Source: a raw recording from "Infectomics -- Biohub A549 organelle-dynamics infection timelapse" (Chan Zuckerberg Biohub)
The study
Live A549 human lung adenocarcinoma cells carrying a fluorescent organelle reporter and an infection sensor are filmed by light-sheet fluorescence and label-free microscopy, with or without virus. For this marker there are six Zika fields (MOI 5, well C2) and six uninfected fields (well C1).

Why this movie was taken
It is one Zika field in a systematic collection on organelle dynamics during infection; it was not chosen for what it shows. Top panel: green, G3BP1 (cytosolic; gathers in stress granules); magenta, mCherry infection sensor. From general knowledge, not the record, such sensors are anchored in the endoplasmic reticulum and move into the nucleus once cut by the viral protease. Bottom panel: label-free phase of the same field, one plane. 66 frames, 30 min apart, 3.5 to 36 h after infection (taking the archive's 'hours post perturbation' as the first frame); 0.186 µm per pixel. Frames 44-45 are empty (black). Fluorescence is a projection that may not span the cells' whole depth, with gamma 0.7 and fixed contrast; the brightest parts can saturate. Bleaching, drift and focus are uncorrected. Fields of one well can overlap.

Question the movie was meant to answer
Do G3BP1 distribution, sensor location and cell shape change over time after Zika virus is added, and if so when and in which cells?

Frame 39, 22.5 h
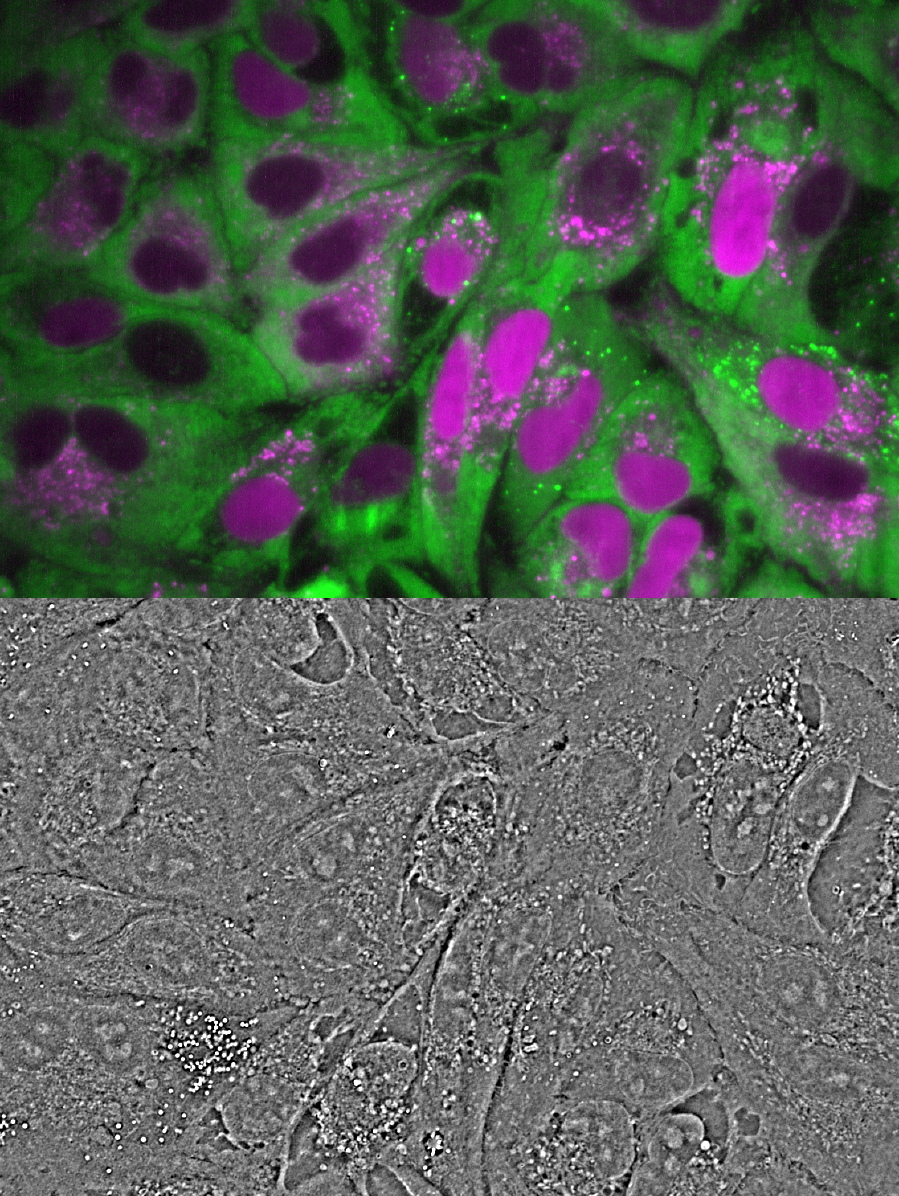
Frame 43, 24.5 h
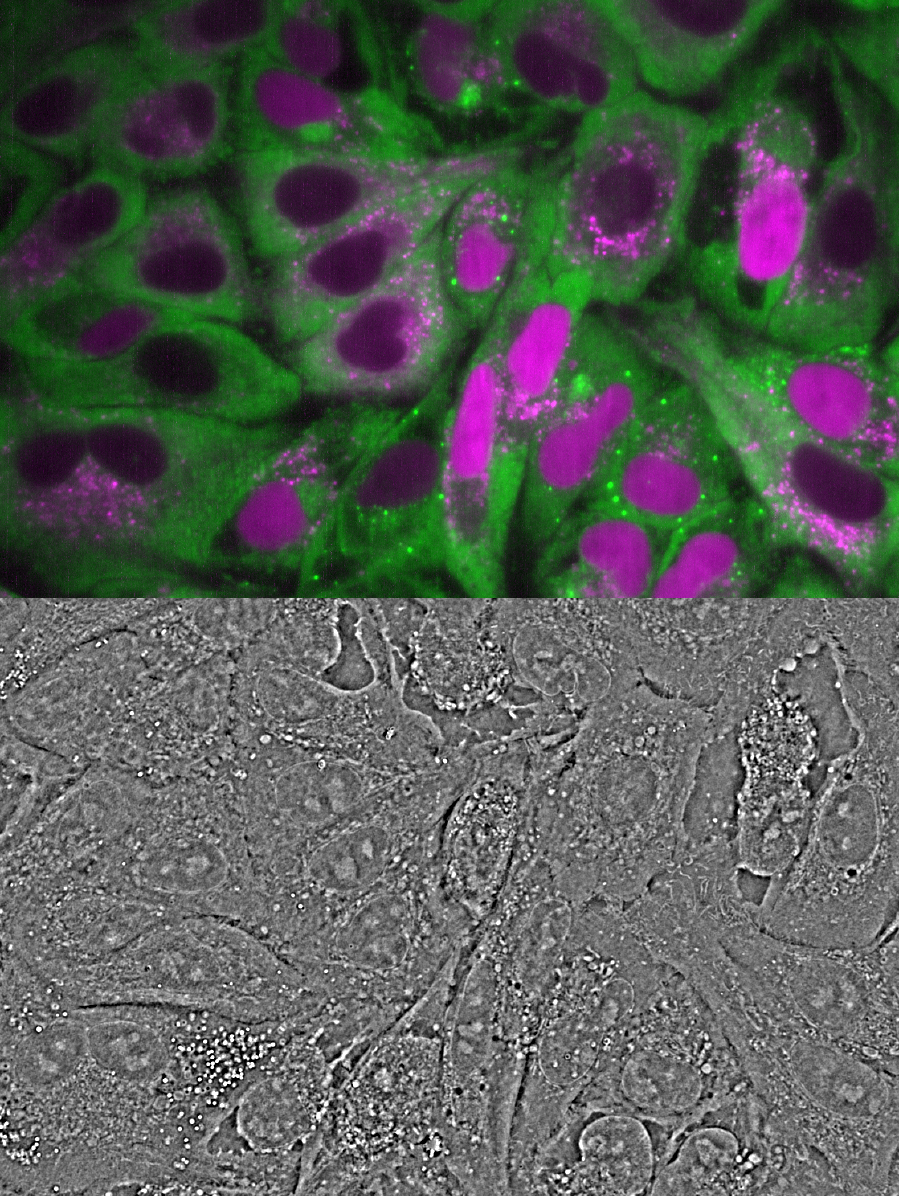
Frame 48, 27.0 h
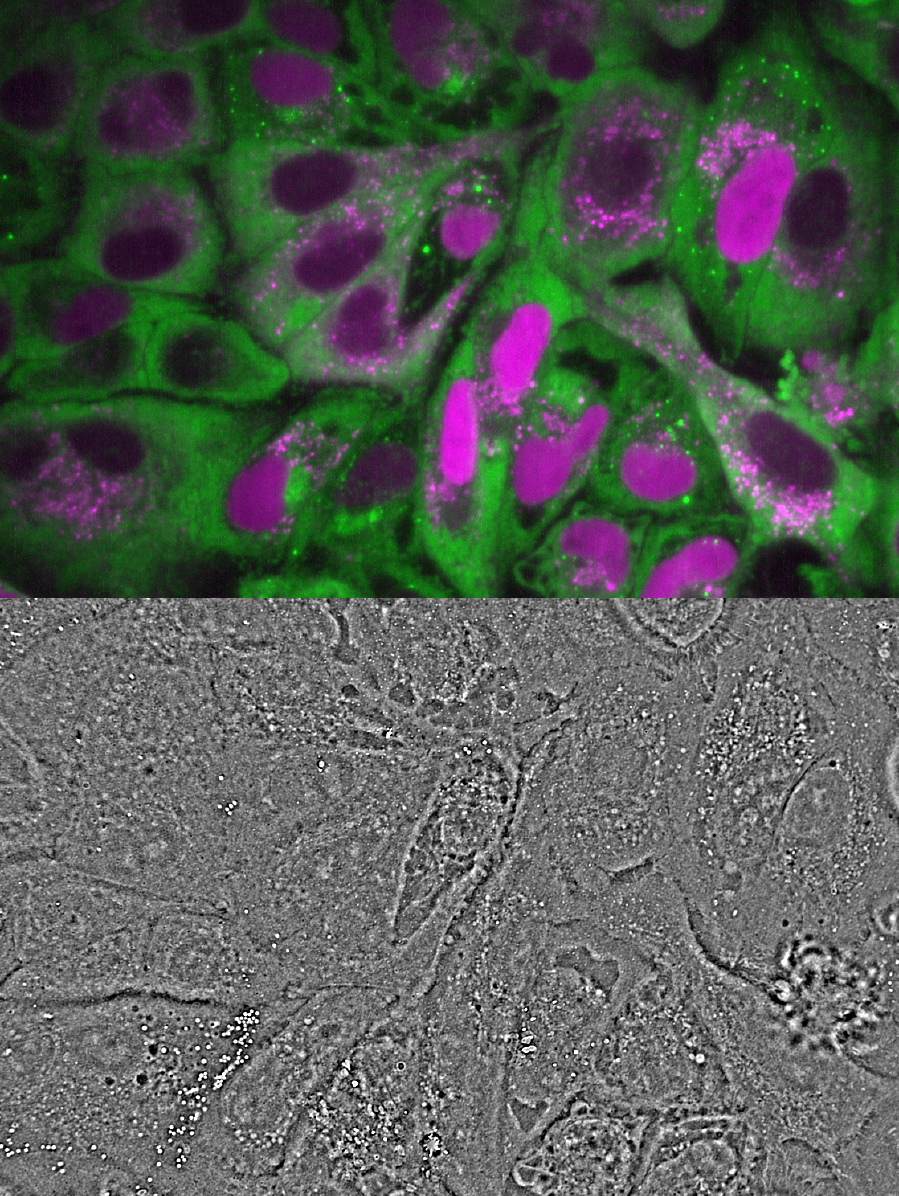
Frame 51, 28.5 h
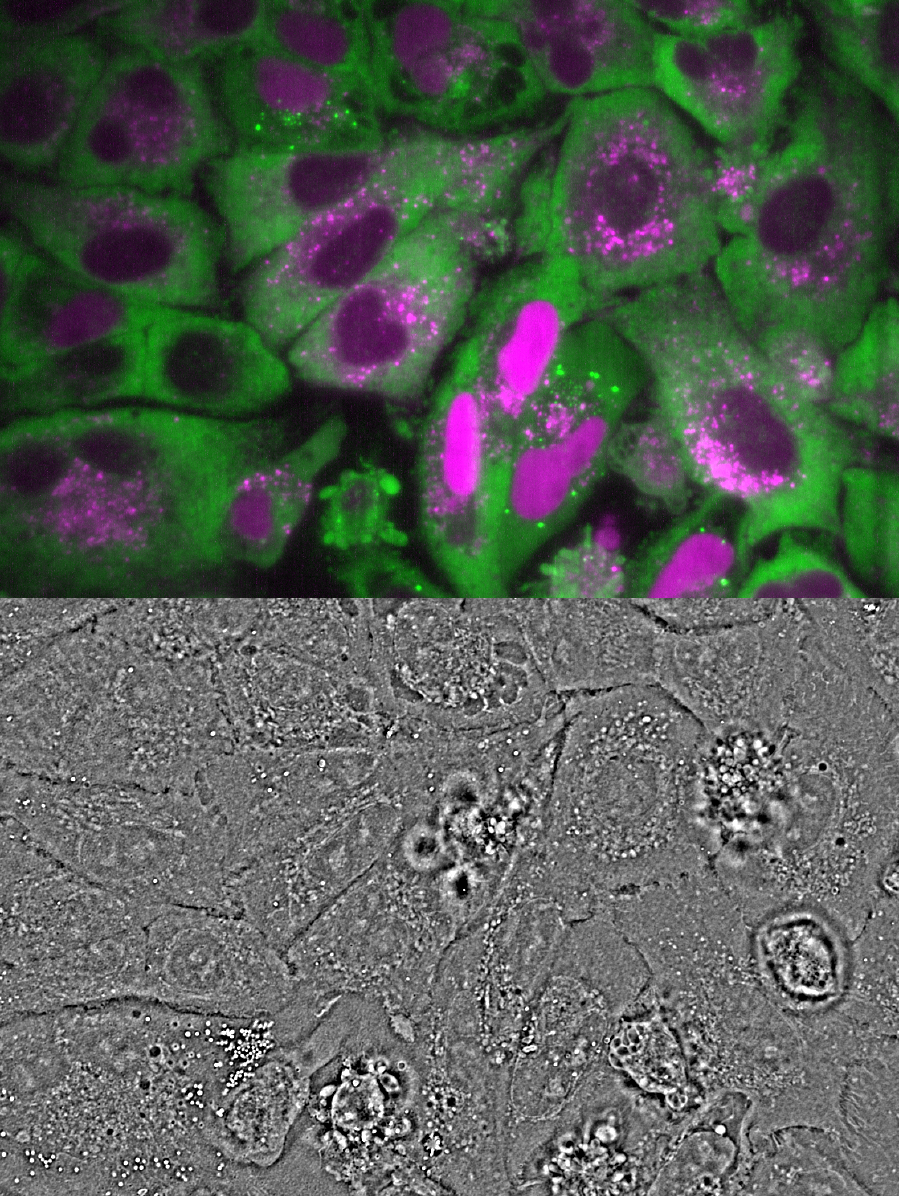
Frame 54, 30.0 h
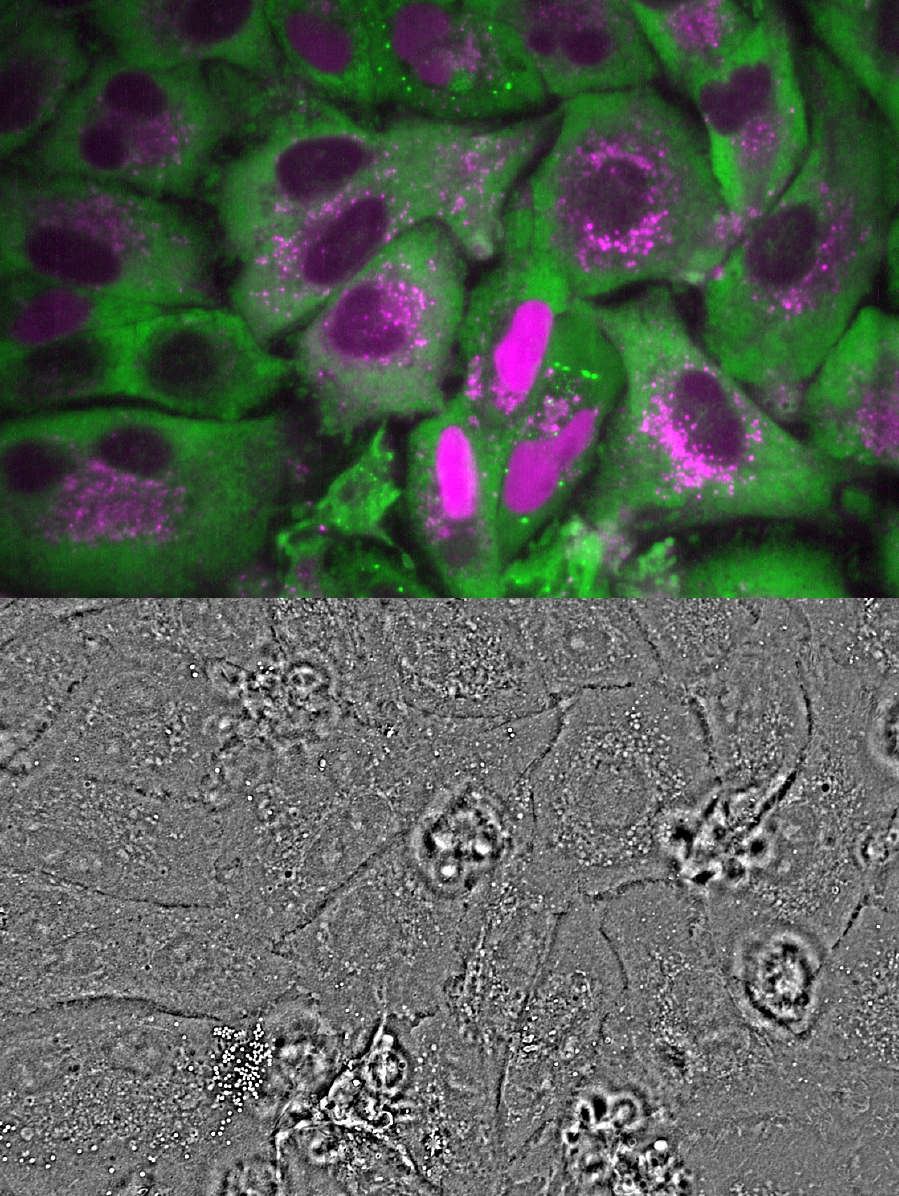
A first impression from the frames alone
A long-lived rounded compartment excludes G3BP1 but holds faint mCherry. Seen: a grey-mauve, G3BP1-poor rounded zone, smaller than the nucleus, lies at the nuclear pole of this cell from about 21-22 h to about 32 h, moving with the cell and bordered by sensor puncta. It is not empty like the later vacuoles, because it carries weak mCherry, and it is far dimmer than the nucleus. The notes do not explain it. Inference: it could be packed ER-derived membrane, such as a viral replication compartment retaining sensor, a dim micronucleus, a swollen ER cisterna, or a thin region of cytoplasm. Smooth vacuoles appear in this same cell near the end of its life.

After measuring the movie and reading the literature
Zika-infected cells show a smooth zone beside nucleus
In a Zika-infected cell the sensor-dotted area next to the nucleus turns, over hours, into a smooth grey patch that is low in G3BP1 and holds a little sensor; it looks like the already well-described membrane compartment in which the virus multiplies, but nothing in the film tests that.

First, what could not be shown. Nothing in this movie labels ER, viral RNA or viral protein, and the raw stack is unavailable, so the identity of the zone is untested. The control test that could be run did not support infection-specificity: uninfected nuclear poles were as low in G3BP1 (median 0.36 in 41 hand-placed spots, against 0.45 in 14 from sensor-positive cells; p=0.10), had the same sensor-to-cytoplasm ratio (2.52 against 2.57), and scored no rougher in texture (0.10 in 19 cells against 0.14 in 9; p=0.10).

The observation itself is real. Beside the lower-left paired nucleus a grey zone, low in G3BP1 and faintly mCherry-positive, travels with the cell from about 21 h to about 32 h. G3BP1 there is roughly 0.3-0.45 of the cell's bright cytoplasm until 31 h, against mostly 0.11-0.18 in the nucleus; mCherry is above cytoplasm but far below the nucleus. These values argue against thin cytoplasm and a micronucleus. Phase shows no vacuole edge; the later empty vacuoles look different.

The zone does not arise from nothing: the same pole is already low in G3BP1 and full of puncta at 17 h, and its core becomes smoother, unevenly, by 23 h. It is not peculiar to this cell. The sister shows one, as do six of nine sensor-positive cells in two other fields of the same well, by unblinded eye; three did not. Two were followed: a puncta-filled area becomes a smooth zone, and a smooth body sits in a concave nucleus. Among 19 uninfected cells viewed close up, none was clear and one was a partial look-alike. Specificity therefore rests on the eye.

The best explanation, at about 68%, is the Zika replication compartment: ER packed beside the nucleus. The chief rival, about 23%, is a normal organelle-rich pole dimmed as the sensor is cleaved. A projection that misses part of the cell's depth could exaggerate smoothness or roundness; persistence for over 10 h makes it unlikely to be the whole cause, but does not exclude it.

The match to print is close. The nearest paper opened describes one large toroidal or spherical ER compartment beside a concave nucleus in 79% of Zika-infected cells at 24 h (PMC8699624); another gives live perinuclear compartments of 50-300 um2 (PMC10754076), and this zone is roughly 55-115 um2 with leaky outlines. What remains new is small: the zone is followed live through reduced G3BP1, although G3BP1 has been reported at Zika replication complexes (PMC6613768). Ordinary crowding explains that equally well. The record reports no result.

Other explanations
1. Ordinary organelle-rich nuclear pole (ER/Golgi/centrosome area) that merely lost sensor through cleavage: about 23%. For: same G3BP1 ratio, same sensor-to-cytoplasm ratio and no rougher texture in uninfected poles. Against, by eye only: smooth rounded outline with peripheral puncta, and a body fitted into the nucleus in one cell.
2. Projection or thin cytoplasm: about 5%. The projection may not span the cell, so puncta or cytosol outside the sampled depth could make a core look smoother, rounder or poorer in G3BP1. Against: mCherry is above cytoplasm while G3BP1 is lower, and the zone persists over 10 h and in several cells; not excluded without the raw stack.
3. Micronucleus or nuclear lobe: about 2%. Against: G3BP1 is about 2-3 times the nuclear level, sensor far below the nucleus, emergence from a puncta-filled area. Micronucleus-like bodies in a control are dark and sharp.
4. Swollen cisterna or vacuole: about 1%. Against: late vacuoles are empty in both channels and sharp in phase.
5. Underlying neighbour: about 1%. Against: it travels with the nucleus for 10 h.

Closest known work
PMC8699624 (passages opened), nearest: Zika gathers the ER into one large compartment beside the nucleus, toroidal or spherical, in 23% of infected cells at 12 h and 79% at 24 h, with a concave nucleus. Same place, similar timing and shape; differs by fixed, antibody-stained SNB19 cells and no G3BP1.
PMC10754076 (passages opened): live super-resolution of Zika perinuclear main replication compartments, 50-300 um2, from merging ER clusters, dsRNA-positive. Same site and size range; differs by ER marker (bright, not dim) and HeLa cells.
PMC7708840 (passages opened): dense central ER tubular matrix at Zika replication sites; fixed super-resolution.
PMC9640912 (passages opened): ER-anchored, protease-released nuclear reporter in live dengue infection, with rising perinuclear ER signal; no G3BP1.
PMC6613768 (passages opened): reports G3BP1 at Zika replication complexes in Huh7; here tagged G3BP1 is reduced in the zone overall, though a small bound pool cannot be excluded.
PMC13517270 (abstract only; passage search in a check found no match): Zika compartment beside the nucleus made from ER.
Left as new: only that the zone can be followed live as a G3BP1-poor patch, and that patch is no poorer than normal poles.

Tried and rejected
Automatic segmentation of all nuclei with a search for the lowest-G3BP1 pole: it missed nuclei and caught gaps, so unused. Infected-versus-uninfected G3BP1 ratio and core texture: no significant separation, and both medians lean against the claim; ROIs hand-placed and unblinded, several off target, some cells counted twice in a check. First automatic tracking of the nucleus jumped between sister nuclei; replaced by hand-seeded positions, whose outlines still merged with the sister nucleus in early frames. Automatic zone detection failed in frames 57-60, where the zone is still visible by eye to frame 58.

